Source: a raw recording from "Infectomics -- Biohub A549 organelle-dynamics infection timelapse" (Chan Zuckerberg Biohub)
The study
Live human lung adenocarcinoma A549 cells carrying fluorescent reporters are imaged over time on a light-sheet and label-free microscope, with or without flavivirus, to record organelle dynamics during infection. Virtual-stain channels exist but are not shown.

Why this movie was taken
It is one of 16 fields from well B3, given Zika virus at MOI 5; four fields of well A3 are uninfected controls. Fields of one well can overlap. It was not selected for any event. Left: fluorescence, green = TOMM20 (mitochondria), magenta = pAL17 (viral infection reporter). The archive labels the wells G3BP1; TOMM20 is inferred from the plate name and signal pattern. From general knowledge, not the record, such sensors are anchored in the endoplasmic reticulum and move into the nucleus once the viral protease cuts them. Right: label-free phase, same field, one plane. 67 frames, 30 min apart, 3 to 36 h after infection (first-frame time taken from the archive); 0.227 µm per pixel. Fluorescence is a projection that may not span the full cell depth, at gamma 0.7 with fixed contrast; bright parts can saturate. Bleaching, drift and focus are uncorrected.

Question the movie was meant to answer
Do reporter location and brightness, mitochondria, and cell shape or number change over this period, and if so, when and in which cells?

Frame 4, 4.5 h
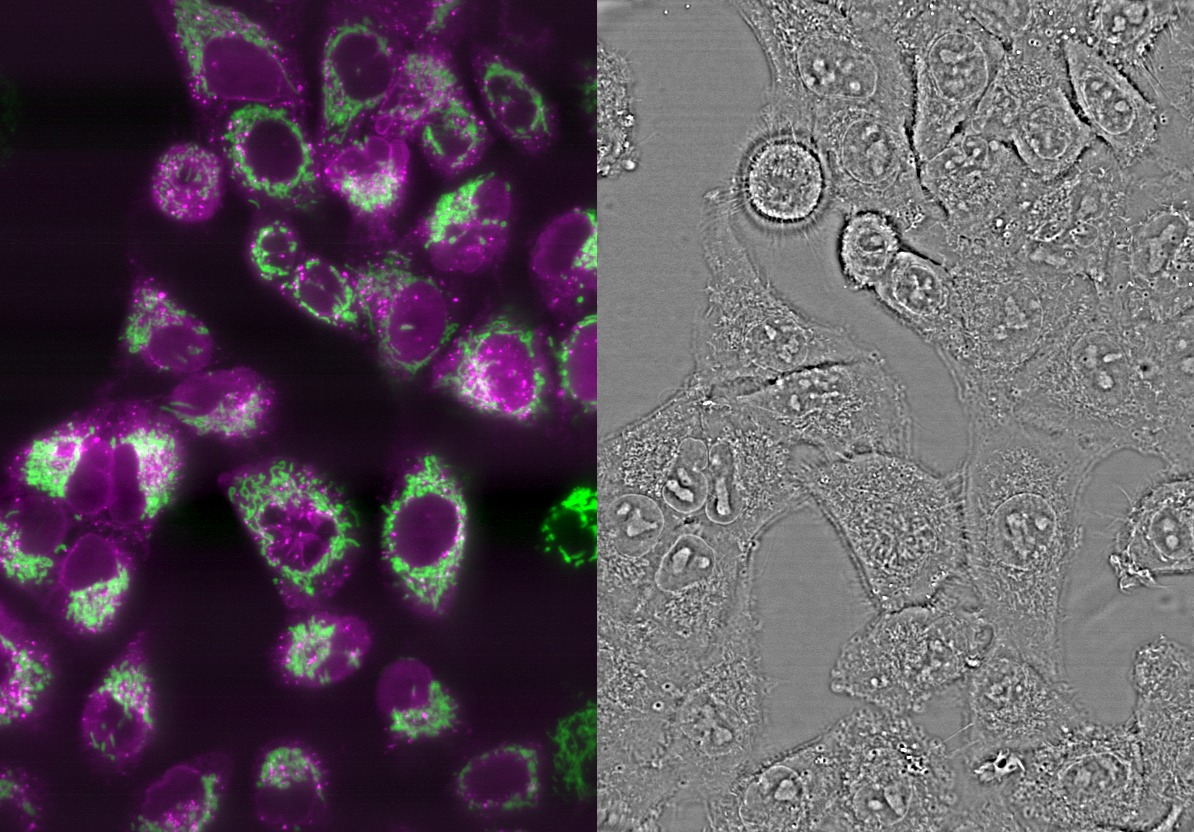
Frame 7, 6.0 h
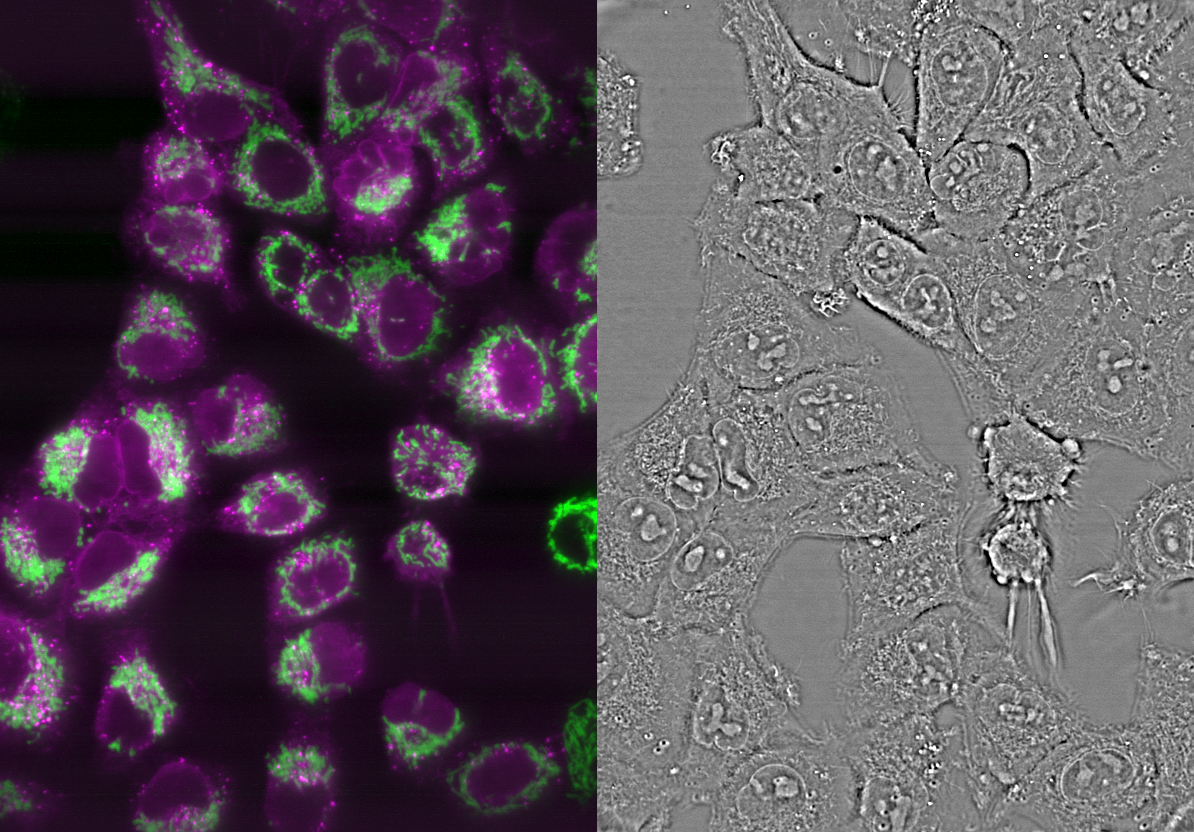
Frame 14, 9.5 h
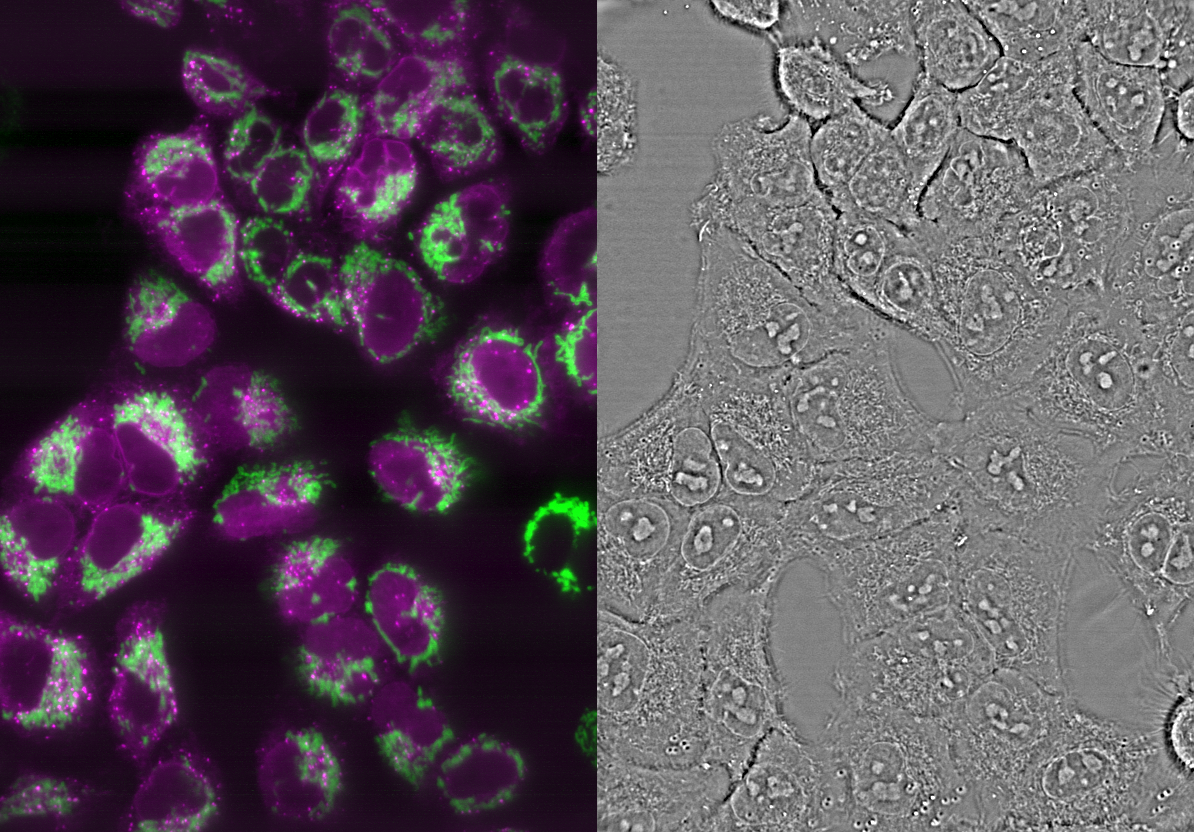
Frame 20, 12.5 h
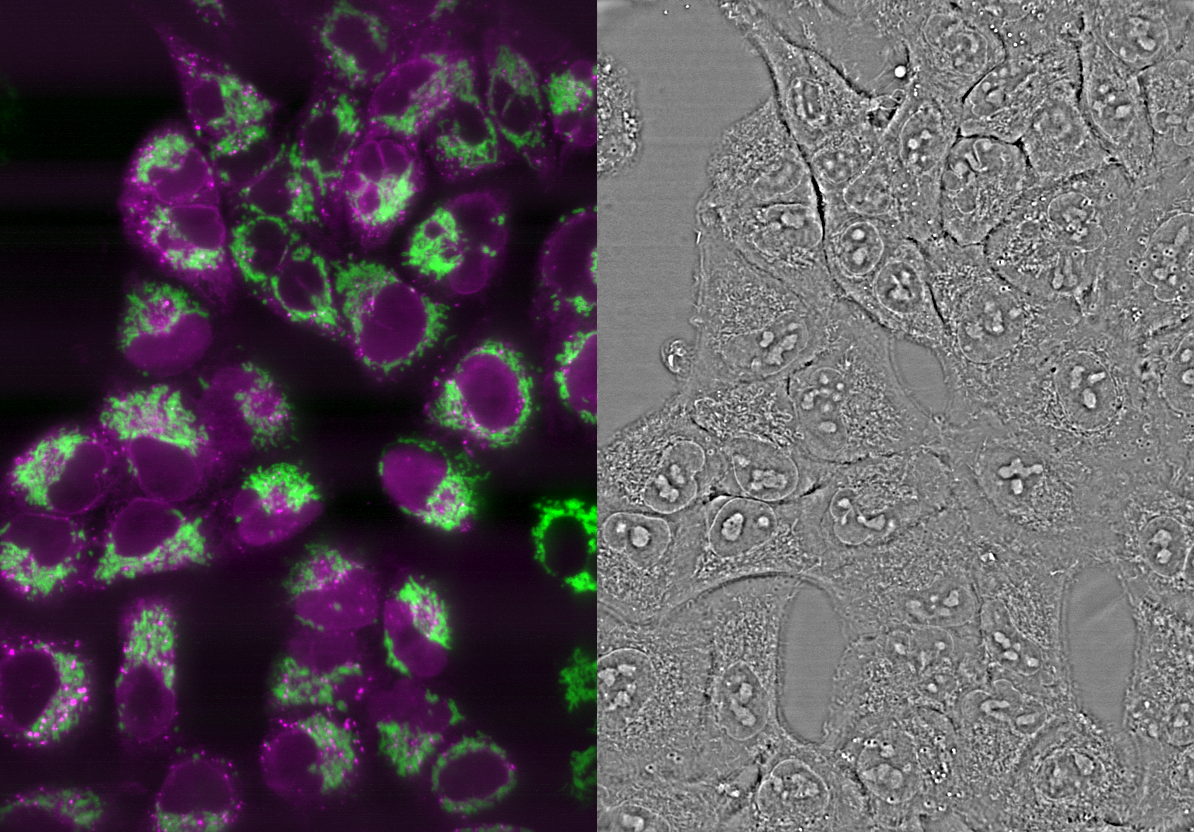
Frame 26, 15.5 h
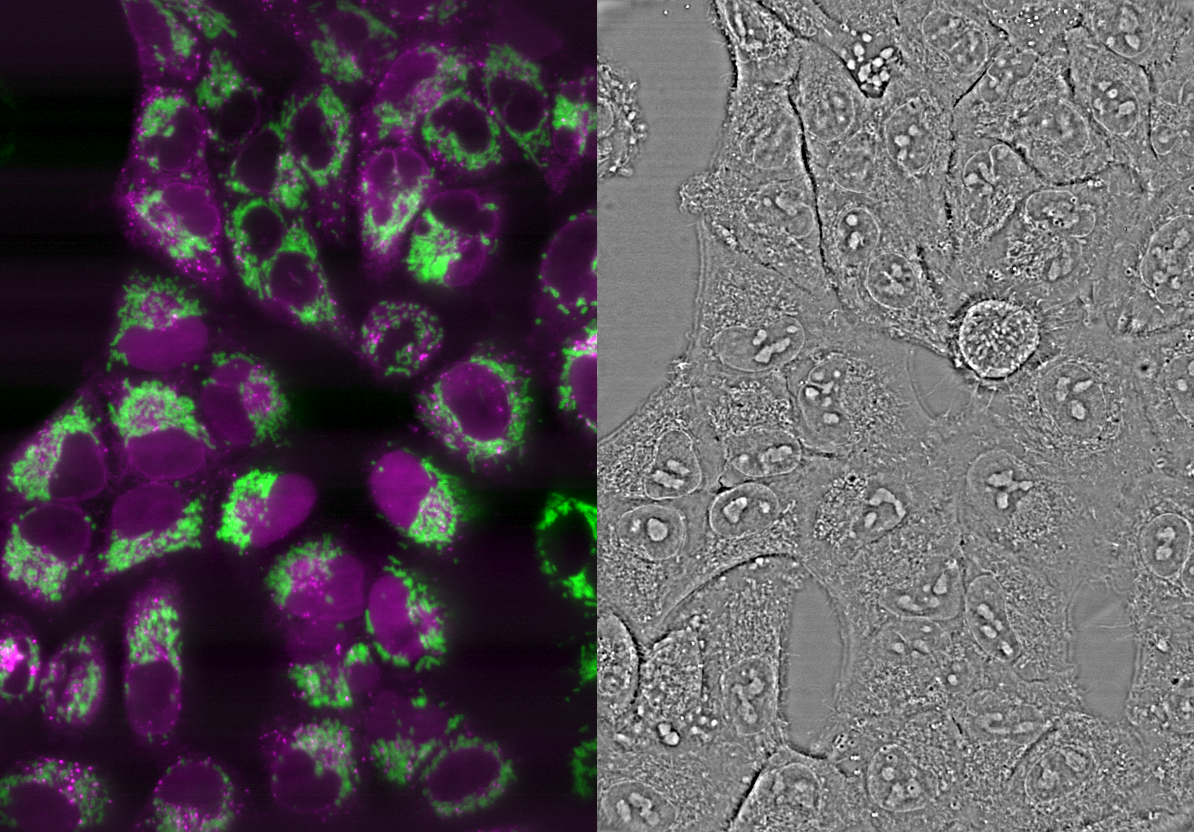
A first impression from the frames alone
Sister cells appear to share the course of nuclear pAL17, while adjacent non-sisters of similar age differ. Followed from division, both B sisters brighten and stay bright to 36 h. Both C sisters and both A sisters brighten, peak at about 20 to 24 h, then dim while still intact. The daughters of the 16 h upper-central division (a fourth pair) both keep rising late. Virus was added before all these divisions, so sisters may inherit the same virus dose, replication state, reporter level or antiviral state. The notes describe these kinetics cell by cell and miss the kinship. Pairs B and C were born within about an hour and touch each other, which argues against a purely local cause. Inheritance of viral or host state is my inference; shared reporter expression is the simplest alternative.

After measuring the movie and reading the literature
Sister cells matched here, not in neighbouring fields
In one Zika-exposed field, six of six pairs of daughter cells showed the same direction of late change in a nuclear infection-reporter signal, but six pairs in three other fields of the same well were no more alike in that change than unrelated cells.

The decisive check came out against a general claim. In three other infected fields of the same well, six sister pairs were no more alike in late reporter change than random pairs (0.345 v 0.340, p=0.47). What follows holds for the main field only.

There, the first reader's lineages are right. Both B daughters climb and stay bright; both C daughters peak near 19 h and lose about half or more of the change; both A daughters peak at 18-23 h and lose about half. With D, E and S added, six of six pairs agree in direction. True sisters are unusually alike among all pairings of these 12 cells (p=0.0003 with hand-placed discs, 0.009 with an automatic finder). The hand discs were placed knowing the pairs. With distance matched, the true pairing is best of only 39.

The contrast with neighbours is strong but not complete: 9 of 11 near non-sister pairs differ more than any sister pair, and two do not. A and D were born within half an hour and go opposite ways, so age alone is not the cause.

Several measurements weaken the story. Level alone is not clearly shared in this field (p=0.08-0.10). The early rise is no more alike in sisters than in neighbours. B nuclei shrink, so their brightness is partly compaction, and total reporter falls in B as well, though less than in A or C. Integrated nuclear signal also falls in D1, E2 and S1.

Could the data handling have made this? A projection of limited depth can turn a change of nuclear shape or height into a change of brightness, and sisters may share shape. Gamma was reversed and saturation is negligible, but depth cannot be checked. Horizontal banding is present; it would not by itself single out sisters.

Cause is untested. Early signal tracks later level (rho 0.67, cells not independent), so inherited reporter expression is the plainest account of any shared level. In the main field sisters still match after dividing by total reporter (p=0.010), which leaves infection timing or promoter state open. There is no viral marker, and sisters in the uninfected well were not compared.

Only two pairs lose signal together; two others, Q and U, disagree. No paper accompanies the data. The nearest paper I opened, PMC9910831, reports similar interferon-related translocation in presumed sisters without live virus; a dengue sensor paper, PMC9640912, shows a linear rise. Left as new is only tracked sisters under a flavivirus sensor, in one field. Worth repeating with blind tracking across all 16 fields before any claim of inheritance.

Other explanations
(1) Chance, few pairs and placing discs while knowing the pairs: the other-field test came out null for slope; but the blind automatic finder still gives p=0.009 in the main field. 20%. 
(2) Shared infection timing, dose or antiviral state: main-field sisters match after dividing late nuclear red by total red at 18-20 h (p=0.010) and in total-red change (p=0.002), and early signal predicts slope weakly (rho 0.37, p=0.24). Against: not repeated elsewhere; no virus or RNA marker; whether mothers were infected before division is unknown. 12%. 
(3) Local environment or uneven illumination and projection: most close non-sisters differ, but sisters are close too, and distance matching leaves 39 pairings. 8%. 
(4) Shared birth time: A and D, born within half an hour, go opposite ways; E, born about 10 h later, behaves like D. 3%. 
(5) Nuclear shape or depth: compaction lifts B and wide nuclei dilute C; integrated nuclear red does not split the pairs cleanly. Contributor.

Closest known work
Nearest opened: PMC9910831 (passages): interferon responders in NIH3T3 given Poly(I:C); neighbouring presumed sisters mostly have similar IRF7 translocation, and a fluctuation test supports transient heritability; the share of responding sisters did not differ significantly between stimulated and unstimulated cells. Same: sister likeness in an antiviral readout. Differs: no live virus, sisters assumed not tracked. 
PMC9640912 (opened, passages): FlavER protease-released nuclear reporter, DENV in U2OS; nuclear signal rises linearly (20-24 h films), mock does not. Same reporter principle; the passages read mention no lineage and no late fall. 
PMC6299096 (abstract only): tracked sisters share fates under cisplatin, not due to proximity. Drug, not virus. 
PMC6039982 (abstract only): pedigree correlations in A549 given a toxin. 
PMC11347022 (abstract only): vaccinia single-cell timing set by viral factors and MOI. 
PMC4697819 (abstract only): phage P22 carrier state gives unlike sisters. 
Left as new: only tracked sisters with a flavivirus sensor, in one field.

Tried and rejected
Wrong lineage assignment: rejected for A, B, C, D, S. Birth time as sole cause: A v D. Uniform bleaching as sole cause of dimming: B nuclei stay bright and S rises beside falling A and C; bleaching still lowers the whole field. Green (TOMM20) change does not follow sisters (p=0.29). Saturation: at most 0.2% of pixels early, 0 later. Automatic finder checked against hand discs: r 0.69-1.00; unreliable before about 14 h and for Q and Z. Withdrawn from my first draft: that touching non-sisters always differ more than sisters, that integrated red gives the same split, and that the time course repeats elsewhere.
Not run: sister comparison in the uninfected well, viral RNA or protein, non-cleavable reporter, cousins, blind hand tracking, the other 12 fields.

